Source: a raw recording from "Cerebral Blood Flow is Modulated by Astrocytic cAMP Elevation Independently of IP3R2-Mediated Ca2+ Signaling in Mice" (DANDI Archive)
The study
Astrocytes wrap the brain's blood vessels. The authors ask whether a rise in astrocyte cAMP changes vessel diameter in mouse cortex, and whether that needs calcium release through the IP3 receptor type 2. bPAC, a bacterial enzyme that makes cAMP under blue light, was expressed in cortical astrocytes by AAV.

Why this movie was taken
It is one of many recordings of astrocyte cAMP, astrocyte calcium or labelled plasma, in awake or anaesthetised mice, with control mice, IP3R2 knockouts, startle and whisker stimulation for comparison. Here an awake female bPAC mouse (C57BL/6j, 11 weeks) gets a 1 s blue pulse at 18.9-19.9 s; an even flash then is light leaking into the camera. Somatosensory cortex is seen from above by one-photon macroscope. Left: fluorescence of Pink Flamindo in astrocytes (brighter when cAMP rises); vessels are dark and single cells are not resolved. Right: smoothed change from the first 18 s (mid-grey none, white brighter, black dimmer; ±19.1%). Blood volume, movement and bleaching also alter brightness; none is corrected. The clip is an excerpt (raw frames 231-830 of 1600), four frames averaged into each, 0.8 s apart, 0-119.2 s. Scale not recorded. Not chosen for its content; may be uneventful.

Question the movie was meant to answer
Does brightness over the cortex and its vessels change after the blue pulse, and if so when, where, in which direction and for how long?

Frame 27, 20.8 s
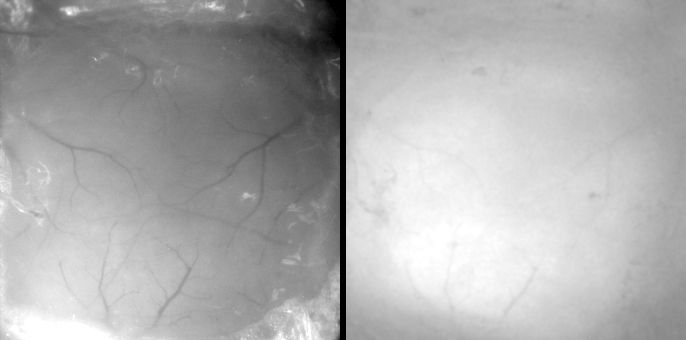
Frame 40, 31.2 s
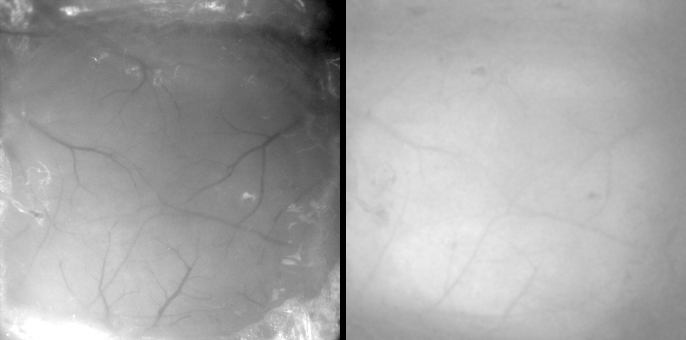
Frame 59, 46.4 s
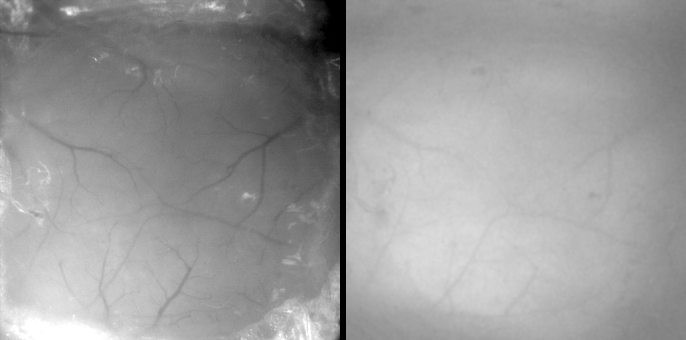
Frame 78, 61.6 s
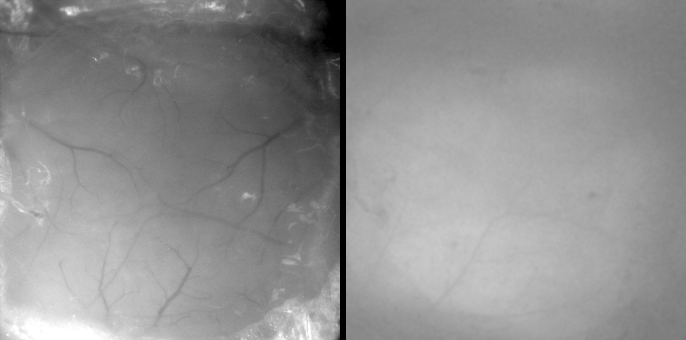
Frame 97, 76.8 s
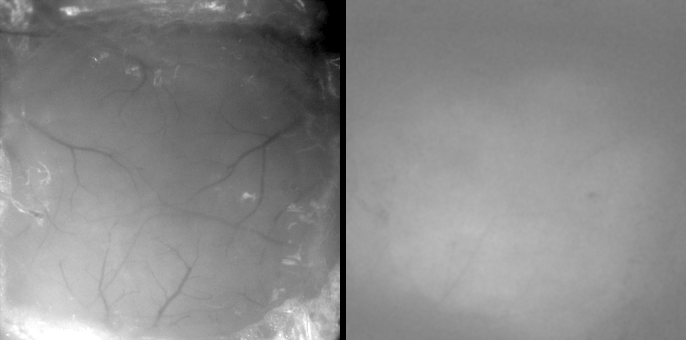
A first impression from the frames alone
Cortex that gains most Pink Flamindo signal later drops below its neighbours, so the peak of the excess moves. Seen: just after the pulse (20.8-31.2 s) the excess peaks in lower cortex near the lower-left branches. By 88-101.6 s that area has dimmer patches and the remaining excess is centred across mid-cortex. The curves must therefore cross; the first area does not simply decay in proportion. This weakens the summary's idea that more cAMP just takes longer to clear. Inference: astrocytes with the strongest cAMP rise may clear it faster, for example through PKA-activated phosphodiesterase (known feedback in other cells). Stronger bleaching or a dark state where light is strongest could give the same crossing, as could regional blood.

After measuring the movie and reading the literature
Brightest cAMP region dims before a weaker neighbour
In two of three mice, after a flash of light that makes the signal cAMP in brain support cells, the cortex that brightened most later became dimmer than a neighbouring patch that had brightened less; the cause is untested.

What could not be tested comes first: no phosphodiesterase inhibitor, cAMP-insensitive sensor or blood-corrected channel exists here, and only one control mouse was opened. The cause is therefore inferred.

Blue light drives bPAC to make cAMP in cortical astrocytes and Pink Flamindo brightens. In this movie lower-left cortex exceeds the right-hand region by 5.3 % after the pulse and lies 0.9 % below it at the end; mid-left cortex goes from +3.9 to -2.1 %, against pre-pulse noise of 0.15 %. The brightest tenth of the map moves about 110 pixels rightwards. Motion and display do not explain it; one-photon mixing of depths might.

The wording must be narrowed. The strongest blocks as a group stay above the rest at 94-102 s, and only 20 of 170 weaker blocks, later 38 of 170, stand clearly above them. The crossing occurs in 4 of 5 bPAC recordings but in 2 of 3 mice: the third shows none after motion correction (0 of 171 blocks). The one control lacks it.

The proposed mechanism, that more cAMP clears faster, is not supported. The fall lengthens from left to right in four recordings and shows no consistent shortening with amplitude (rho 0.14, 0.35, -0.11, -0.11, 0.74); weak upper-left cortex falls at least as fast as the strongest tenth. One result leans the other way: with a drift allowance the second mouse gives -0.32. Equally, the idea that more cAMP lasts longer is only loosely borne out: amplitude against half-time is 0.19 to 0.82 in blocks and weaker in most recordings after drift correction, although pixelwise it looked stronger.

One common clearance rate with regional spread of starting cAMP describes the curves as well as regional rates, with one more parameter. Pink Flamindo has Kd 7.2 uM and Hill 1, and responses to bPAC lengthen with light, so gain and duration need not agree. A 3 s pulse lasted longer without a clearly higher plateau, but in one anaesthetised recording.

Bleaching fits poorly: control differences are about 0.3 % and the mid-left dip partly recovers, yet the -0.71 correlation in the second mouse's last map leaves some room. Blood may contribute; its side reverses between mice while the shift does not. Agreement of maps between two mice in camera coordinates (r=0.90) suggests light or injection layout.

The nearest opened paper is PMC5544736. The source paper could not be reached. What is left as new is modest: amplitude and duration of this signal part company regionally in two mice.

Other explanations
1. Dose-driven faster clearance (PKA-activated phosphodiesterase). For: A falls in less time than B. Against: fall duration does not shorten consistently with amplitude (rho above; with drift -2: -0.12, 0.23, -0.12, -0.32, 0.56), and weak upper-left cortex falls at least as fast as the top decile (22 vs 38, 21 vs 35, 27 vs 36, 24 vs 33, 20 vs 42 s; drift -2 narrows it to 30 vs 32 in 253). For it, weakly: 253 gives rho -0.32 with drift. Needed test, inhibitor, cannot be run. About 10%.
2. Fixed regional difference in clearance rate, independent of dose. Fits as well as spread of load. About 12%.
3. Bleaching or blue-light dark state. Control just after the pulse: A, A2, B, C 0.06, 0.01, 0.10, 0.08 %; late A-B +0.2 to +0.3, A2-B about -0.3 % against -0.9 and -2.1 % here. A2-B partly recovers (-2.07 to -1.41 main; -1.99 to -0.29 in 253). For it: in 253 early amplitude correlates -0.71 with the last map, and A-B does not recover in main. One control, other mouse, brighter sensor. About 8%.
4. Regional blood volume. Vessel/tissue contrast falls more on the right in main (-2.3 vs -1.1 %) and recovers by 119 s, which could lift B late; in 253 the side order is reversed yet the shift goes the same way. No isosbestic channel. About 10% as main cause.
5. Light or injection layout: late residual maps agree between main and 253 in camera coordinates (r=0.90), not 222 (0.37). This may set the pattern under any mechanism.
6. Motion, clipping, display: excluded in main.

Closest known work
PMC5544736 (opened; nearest): Pink Flamindo with bPAC in HeLa cells, and Pink Flamindo in cortical astrocytes in vivo. Same sensor and enzyme; peak and duration depend on blue-light duration; Kd 7.2 uM, Hill 1.01; blue light alone does little. Differs: no regional curves crossing in the passages read. Left as new: only that regional gain and duration can part company across living cortex, in 2 of 3 mice.
PMC8522238 (opened): longer pulses give larger, longer cAMP currents in neurons; bPAC half-decay 10 s. Differs in cell and readout.
PMC6981284 (opened): Pink Flamindo in cortical astrocytes under noradrenergic drive, two-photon; no bPAC.
PMC12554215 (opened): DdPAC in cortical astrocytes; no decay imaging found by the words searched.
PMC3831346 (not opened, abstract): transient cAMP signals differ between striatal neuron types; PDE2 control.
PMC2908681 (not opened, abstract): model of PDE4 and cAMP microdomains.

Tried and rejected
Pixelwise amplitude/half-time correlation (0.88 main, 0.87 in 236, 0.56-0.74 others) was first read as strong proof that stronger regions last longer; in blocks it is 0.69, 0.82, 0.19, 0.47, 0.72 and with drift -2 it is 0.37, 0.67, 0.41, 0.15, 0.64, so that claim was weakened. Blue leak as a light map in bPAC mice is contaminated by cAMP still rising; only the control leak was used (A 690, A2 714, B 733, top 494 raw). Fits with free drift hit their bound (-4), so drift was fixed at several values. Shared-tau fits of 236 and 253 with very large spread are poorly determined. Direct literature evidence on PKA-phosphodiesterase feedback in cortical astrocytes was not found.

